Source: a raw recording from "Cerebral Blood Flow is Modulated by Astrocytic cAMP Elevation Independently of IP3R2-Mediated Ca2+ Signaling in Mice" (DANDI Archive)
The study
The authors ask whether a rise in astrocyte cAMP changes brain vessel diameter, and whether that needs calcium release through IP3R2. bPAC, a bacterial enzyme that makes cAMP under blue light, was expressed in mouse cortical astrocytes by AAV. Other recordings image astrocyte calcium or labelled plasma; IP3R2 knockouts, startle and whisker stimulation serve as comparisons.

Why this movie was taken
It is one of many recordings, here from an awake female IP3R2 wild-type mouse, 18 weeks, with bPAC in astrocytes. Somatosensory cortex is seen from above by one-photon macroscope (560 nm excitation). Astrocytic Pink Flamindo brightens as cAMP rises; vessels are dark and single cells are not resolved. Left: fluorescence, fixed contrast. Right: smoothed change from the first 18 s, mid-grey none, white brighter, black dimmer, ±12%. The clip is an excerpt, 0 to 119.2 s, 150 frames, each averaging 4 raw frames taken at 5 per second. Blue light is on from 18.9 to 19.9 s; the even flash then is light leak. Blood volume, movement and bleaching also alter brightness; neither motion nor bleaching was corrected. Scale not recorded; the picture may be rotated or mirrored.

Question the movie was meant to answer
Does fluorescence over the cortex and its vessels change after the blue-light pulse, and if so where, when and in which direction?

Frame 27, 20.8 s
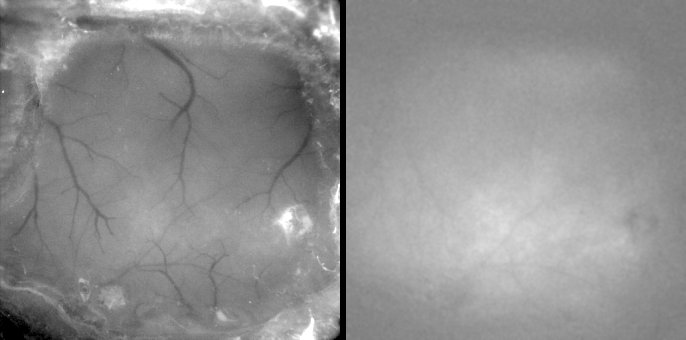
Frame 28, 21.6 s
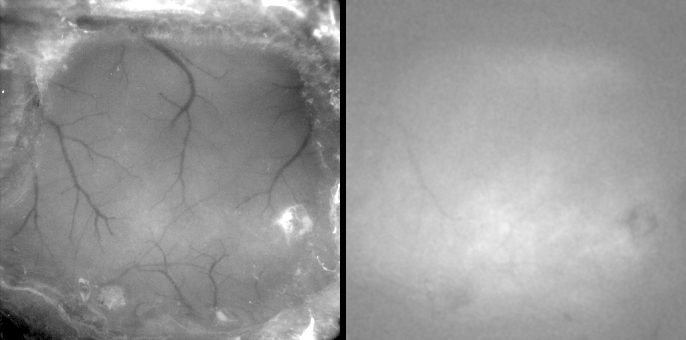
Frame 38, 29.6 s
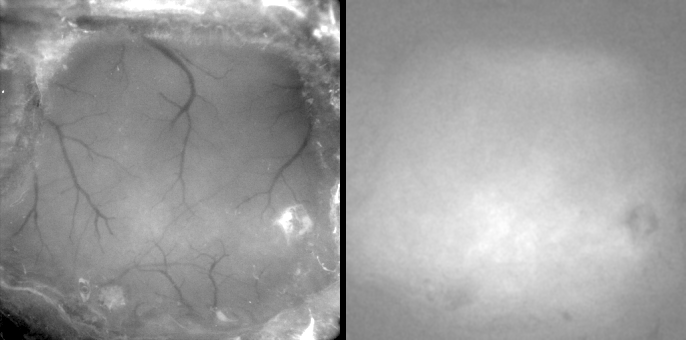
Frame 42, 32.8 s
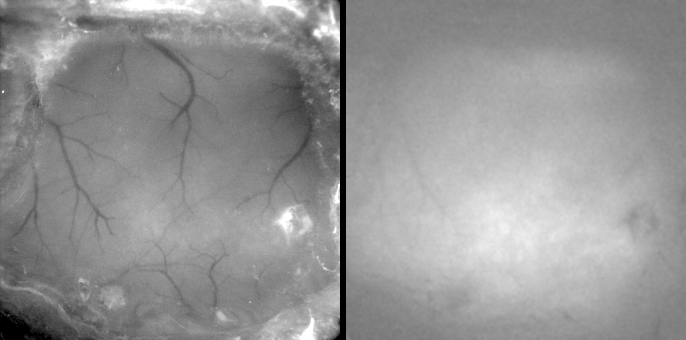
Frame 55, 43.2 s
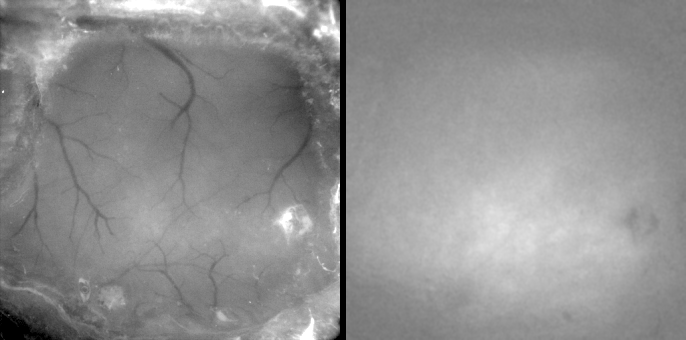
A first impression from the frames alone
The cAMP-reporter gain does not fade uniformly: the longest-lived patches are not the ones that gained most. From 20.8 to 30.4 s the strongest Pink Flamindo gain lies on the lateral-tree side of the fine oblique branch. By 64.0 to 74.4 s that area has almost gone, and the remnant is a row of small patches lying mostly across the branch toward the bright marginal patch, with a fainter patch near the end of the central trunk. My notes called this shrinking in place, which understates the change in pattern. Uniform clearance would keep the ranking of patches. Inference: astrocyte territories may differ in phosphodiesterase activity or bPAC load, or the sensor may be near saturation in patches with high cAMP, so amplitude and duration come apart. Uneven bleaching or blood volume could also reshape the map.

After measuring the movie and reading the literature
CAMP glow lasts longer on one side
After one blue-light pulse, astrocyte cAMP signal lasts longer on one side of the view than where it first rises highest, and because four of the five mice show nearly the same lean in the same camera direction as the blue flash, uneven light is the likeliest, though untested, cause.

What cannot be settled comes first. The cause needs a light-dose series, bPAC histology, a phosphodiesterase block and a sensor-only control; none was available. One test I ran also overturned an earlier reading of mine: the fading pattern is not private to each mouse.

Astrocytes here make cAMP when blue light activates bPAC, and Pink Flamindo brightens. The first reader proposed that the places gaining most are not those staying bright longest. This holds in part. Early gain explains about half of the late variation, and the brightest 5% of pixels shift about 45 pixels right. At equal early gain the left keeps 15% and the right 26%; the same mouse's second recording gives 14% and 24%. The unsmoothed panel gives the same answer as the smoothed one, and removing clipped pixels in the second recording does not change it, so display processing did not make it. The excerpt ends at 119 s, which leaves the true baseline uncertain.

The claim must be narrowed. The highest-gain block is still 3rd of 81 late, and 1st of 83 in the second recording. What has vanished is its left flank. The small late patches were already present early, and a smooth decay field times the early map explains about 90% of the late map. A fine residual repeats in the one replicate (r 0.94, null maximum 0.20).

The retained fraction leans toward the same corner of the camera view in 5 of 6 recordings, 4 of 5 mice. The blue flash leans that way in 6 of 6; early gain and resting brightness do not. Given those two, the flash still tracks retention (partial r 0.41-0.91). I infer that uneven light, perhaps with uneven enzyme, makes more cAMP there, and that a near-saturated sensor or clearance turns it into time. The near-linear decline fits but barely beats an exponential in some recordings.

Against this: knockout 276 has the flash lean without the retention lean; the flash does not predict the fine patches; it is contaminated by vignetting and early cAMP; one other mouse (281) shares a residual after the flash is removed (r 0.74); and similarly placed windows would align an anatomical gradient too. Blood volume is disfavoured by vessel contrast of the wrong sign, but capillaries were not measured.

The nearest paper opened, PMC5544736, shows that peak and duration follow light duration in bPAC cells. What is left is a spatial description in living cortex. The source paper could not be found or read.

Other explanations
1. Intrinsic regional difference in astrocyte cAMP clearance (phosphodiesterase, territories), about 12%. For: a lean common to 4 of 5 mice could be anatomy; a fine residual repeats within this mouse at r 0.94 (shifted null max 0.20); shared residual with 281 (r 0.74). Against: flash shares the lean; residual mostly weak for 273 and 293; KO 276 lacks it. No inhibitor or histology.
2. Evoked blood-volume change, about 12%. For: would repeat by trial and could share anatomy; vessels do change contrast; KO 276 is visibly dominated by vessels late. Against: slow-minus-fast difference reaches 2.6-2.9% near 60 s and is nearly gone by about 86-91 s, while lateral-tree vessel contrast goes from -0.23/-0.36% early to +0.13/+0.06% late, the wrong sign for extra blood there. Capillary volume not measured, so not excluded.
3. Sensor buffering by high expression, about 2%. Against: resting brightness given peak predicts little (partial r 0.12, 0.18).
4. Bleaching or baseline choice, about 2%. Against: stands under three corrections; 96-119 s loss is similar at the three spots. The baseline assumes recovery by the end of the excerpt.
5. Motion, clipping, smoothing, frame averaging, about 2%. Against: drift 0.1 px or less; unsmoothed panel agrees; clip-free result agrees; 0.8 s averaging is short against 35-43 s half-times.

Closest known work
Nearest, opened in part: PMC5544736. Same sensor and bPAC; peak and duration depend on blue-light duration in HeLa cells; Kd 7.2 uM. No spatial map; its in vivo part uses forskolin and IBMX.
PMC3831346 (passages): forskolin pulses in striatal slices; half-off 4.3 min in D2 against 2.5 min in D1 neurons, a difference almost removed by blocking phosphodiesterases. Neurons in slices; amplitude and duration rise together.
PMC6981284 (passages): Pink Flamindo in cortical astrocytes in vivo; response sizes differ between cells without following resting brightness. Receptor-driven; amplitude in the passages read.
PMC8522238: abstract only; bPAC dark activity. 
LEFT AS NEW: only the description that fading is spatially uneven over awake cortex and not set by early amplitude, in 5 of 6 recordings.

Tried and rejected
- Uniform scaling, or a quadratic of early gain: leaves 37-57% (main, about 46-59%) of late variance unexplained in the lower-cortex region; a larger region in a check leaves less, 25-32%.
- My first claim that each mouse has its own layout was by eye and wrong: measured maps share a lean in 4 of 5 mice. Withdrawn.
- The r 0.95-0.98 between-recording residual is weak evidence for patches: shifted maps reach 0.95, median 0.70, since it is a broad gradient. The fine residual (0.94, null max 0.20) replaces it.
- Per-pixel decay times: repeat r 0.87-0.92, fine scale only 0.45-0.69.
- Flash for fine patches: r about 0.
- Not testable here: bPAC or barrel histology, scale, dose series, phosphodiesterase block, sensor-only control. Genotype: two knockout recordings disagree.

